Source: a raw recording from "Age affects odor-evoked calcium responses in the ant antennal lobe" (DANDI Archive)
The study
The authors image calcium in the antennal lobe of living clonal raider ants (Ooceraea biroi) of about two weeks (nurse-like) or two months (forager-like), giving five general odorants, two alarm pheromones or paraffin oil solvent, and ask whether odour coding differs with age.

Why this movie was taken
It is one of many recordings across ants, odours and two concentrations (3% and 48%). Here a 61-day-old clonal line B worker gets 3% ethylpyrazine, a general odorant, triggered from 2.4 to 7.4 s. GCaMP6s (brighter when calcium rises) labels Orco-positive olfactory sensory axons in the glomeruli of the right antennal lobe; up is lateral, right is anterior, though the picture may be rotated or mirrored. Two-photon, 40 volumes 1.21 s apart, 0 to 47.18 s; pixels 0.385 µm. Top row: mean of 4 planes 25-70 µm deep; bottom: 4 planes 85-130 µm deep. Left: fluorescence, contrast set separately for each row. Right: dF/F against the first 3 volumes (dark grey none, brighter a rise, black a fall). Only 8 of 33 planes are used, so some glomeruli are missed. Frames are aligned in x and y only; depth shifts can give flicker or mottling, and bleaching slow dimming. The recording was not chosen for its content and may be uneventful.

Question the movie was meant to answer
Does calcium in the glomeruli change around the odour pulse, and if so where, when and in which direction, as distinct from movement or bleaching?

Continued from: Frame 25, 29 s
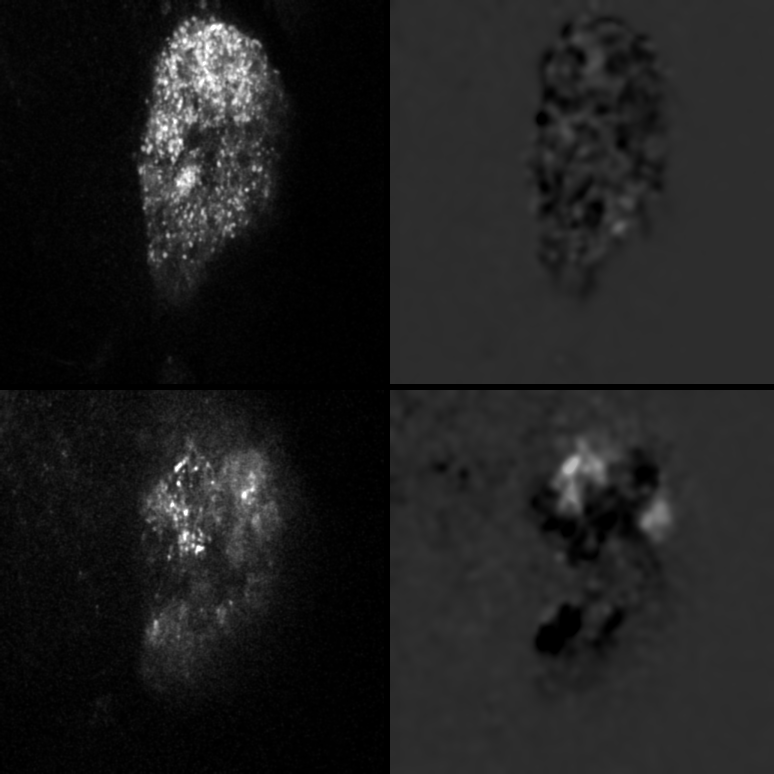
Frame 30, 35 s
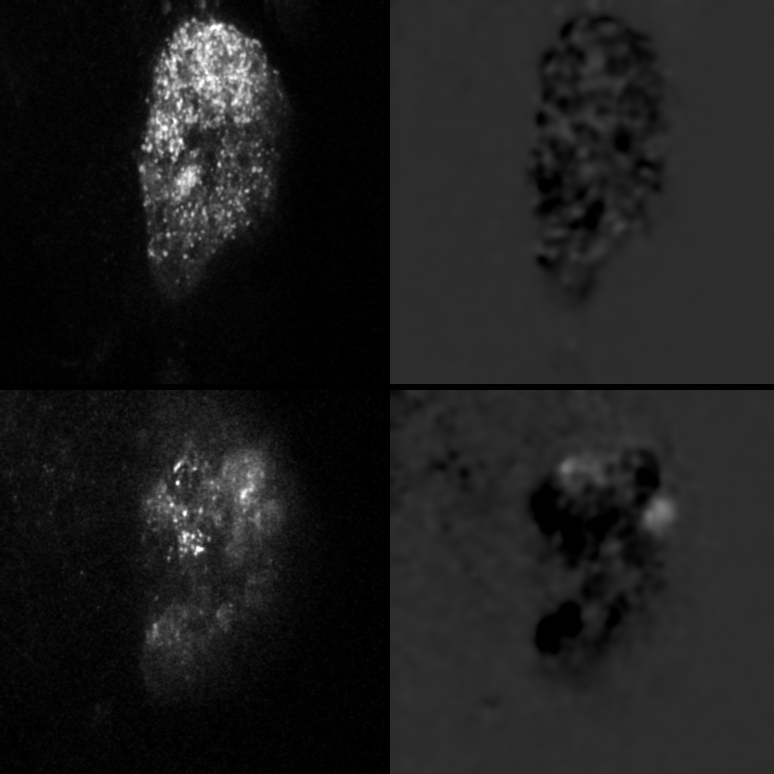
The deep neuropil probably shifts depth again, carrying the axon-like processes of the lateral patch partly out of the sampled planes. Their branched gain holds steady from 29 to 31 s, drops by 33 s and is only a faint remnant at 35 s, when most streaks have dimmed in the raw signal. Loss meanwhile deepens in the posterior-lateral group and around the central varicosities, and the medial group stays dark. Bleaching may add to these losses but would not be so patchy. At 33 s the superficial anterior-medial gain briefly returns as the lateral patch falls, but it was also weakly present at 29 s while that patch was bright, so the two depths do not simply move in step.

The sensory terminals of the anterior marginal glomerulus stay above baseline almost 28 s after the triggered pulse, compact and round again by 33-35 s. Their gain is now about 32%, down from about 38% at 29 s. The neighbouring glomeruli dim by a similar share, and relative to them the signal holds, so bleaching or drift probably accounts for much of the decline. Sustained receptor firing or odour lingering at the antenna remains the likeliest reason for so long a signal.

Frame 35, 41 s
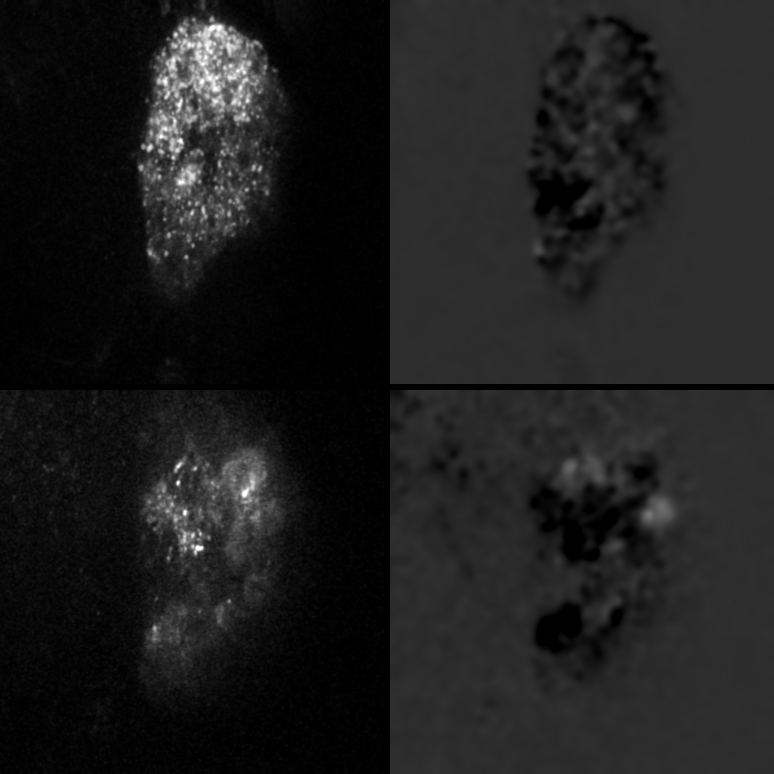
The deep neuropil probably keeps swinging in depth around a position well away from baseline, while the superficial lobe also drifts further. The lateral patch brightens at 36 s, fades by 39 s, peaks at 40 s and drops again by 41 s. Such irregular, second-scale reversals long after the pulse fit axon-like processes crossing the sampled planes, though brief spontaneous firing could contribute.

Superficially, the loss along the posterior side, already present at 35 s, eases at 36 s, deepens again from 38 s and merges around the mid-lobe cluster by 41 s, where the cluster looks smaller in the raw signal. Its terminals have probably moved partly out of depth; a local calcium fall is possible. The anterior-medial gain returns only at 36 s, this time as the deep lateral patch rises.

The anterior marginal glomerulus is still 21-26% above baseline almost 34 s after the pulse, about half its gain at 13 s. Part of that decline is shared with the neighbouring tissue, so bleaching or drift contributes, and the calcium itself may be clearing slowly. A gradual decline suits a fading response better than a fixed displacement.

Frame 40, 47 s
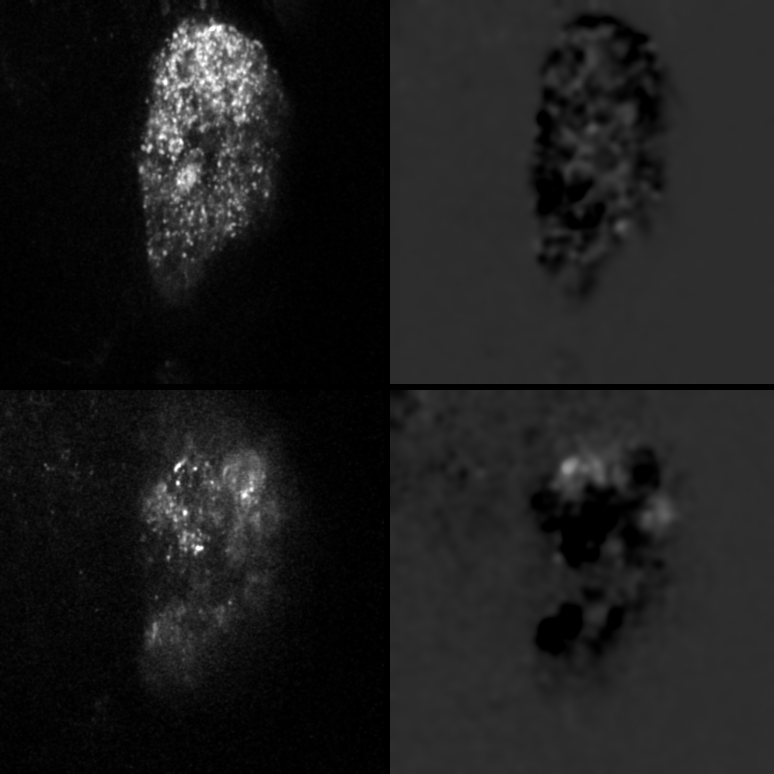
The deep neuropil keeps moving through the sampled planes to the end of the recording, with no new odour-locked activity. The lateral patch surges at 42 s, sinks by 45 s, surges again at 46 s and partly falls by 47 s, while its axon-like streaks sharpen and soften. A small superficial anterior-medial gain is clearest at 42 and 46-47 s, so both depths probably share some of this movement. The posterior-lateral and medial groups stay well below baseline, probably displaced, with bleaching perhaps adding to the loss.

The sensory terminals of the anterior marginal glomerulus are still about 17% above baseline, down from 26% at 41 s, and further above their dimming neighbours. The patch dips by a few per cent when the lateral patch surges, so movement modulates it, but too weakly to have produced it.

Overall, these planes show one probable response to 3% ethylpyrazine: a delayed, prolonged calcium rise in a single anterior glomerulus, beginning about 6 s after the trigger and peaking near 54% at 12-13 s. The same glomerulus rises at the same time in this ant's second ethylpyrazine trial and not with propionic acid, and two other old ants show a similarly timed anterior rise to ethylpyrazine. Everything else looks like movement and bleaching, although unsampled glomeruli could also have responded.

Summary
Olfactory sensory axons carry receptor-Orco activity from the antenna into antennal-lobe glomeruli, where terminal calcium drives transmitter release. GCaMP6s here reports that input, not the lobe's output. Before the trigger, the superficial terminals were densely packed and only mottled, while deeper signal already shifted between volumes. During the 2.4-7.4 s pulse no glomerulus showed a sustained rise. Just afterwards, one glomerulus about 10 µm across, at the anterior margin of the deep neuropil, began to brighten: about 13% at 8 s, 33% at 11 s and 54% at 13 s. It held above 40% to about 25 s, then declined to about 17% at 47 s, partly with lobe-wide dimming. The deep lateral patch brightened at 7-8 s, was below baseline by 10 s and reversed irregularly to 47 s as axon-like processes appeared and vanished, so tissue probably moved through the sampled depths. Loss deepened in the deep medial group and, from about 27 s, around the central varicosities. The superficial lobe gained locally and briefly, and gradually lost signal posteriorly, most clearly after 24 s.

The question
Probably yes, in one glomerulus. Calcium in the sensory terminals at the deep anterior margin rises from about 8 s, some 6 s after the trigger, peaks at 12-13 s and stays raised to the end. A second trial of 3% ethylpyrazine in this ant raises the same glomerulus with the same timing, two other 61-day-old ants show a similarly timed anterior rise, and propionic acid in this ant does not, so movement or bleaching is an unlikely cause. The lag probably includes odour travel to the antenna, but the movie does not report when odour arrived, so an offset response is not excluded. The other changes look like movement: the lateral reversals preceded the odour (0-2 s), continued to 47 s and also occur with propionic acid. Bleaching may add to the late losses, but is too uniform to explain their patchiness. Unsampled glomeruli could also have responded.

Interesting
1. The anterior glomerulus outlasts the pulse by almost 40 s. I am fairly confident that this is calcium, but not why it lasts: lingering odour, prolonged receptor firing or slow calcium clearance would all serve. In carpenter ants, projection-neuron responses usually return over several seconds (PMC2841603). Measuring odour at the antenna with a photoionisation detector, pulses of different lengths and solvent trials would separate these.

2. The deep lateral axon-like processes sharpen and vanish over seconds, before and after the odour. Muscle activity or haemolymph pumping may move the lobe. I am fairly confident of movement, but not of its cause. Faster imaging alongside video of the antennae and mouthparts, or recordings with muscles immobilised, could test this.

3. The deep medial group loses signal and fine texture, from intermittent loss early to strong loss at 29 and 47 s. Depth drift with bleaching is likeliest, because this ant's second ethylpyrazine trial does not show the loss; falling spontaneous activity or presynaptic inhibition is possible, with low confidence. A calcium-insensitive red marker in the same axons, no-odour recordings and GABA-receptor blockers would help distinguish them.

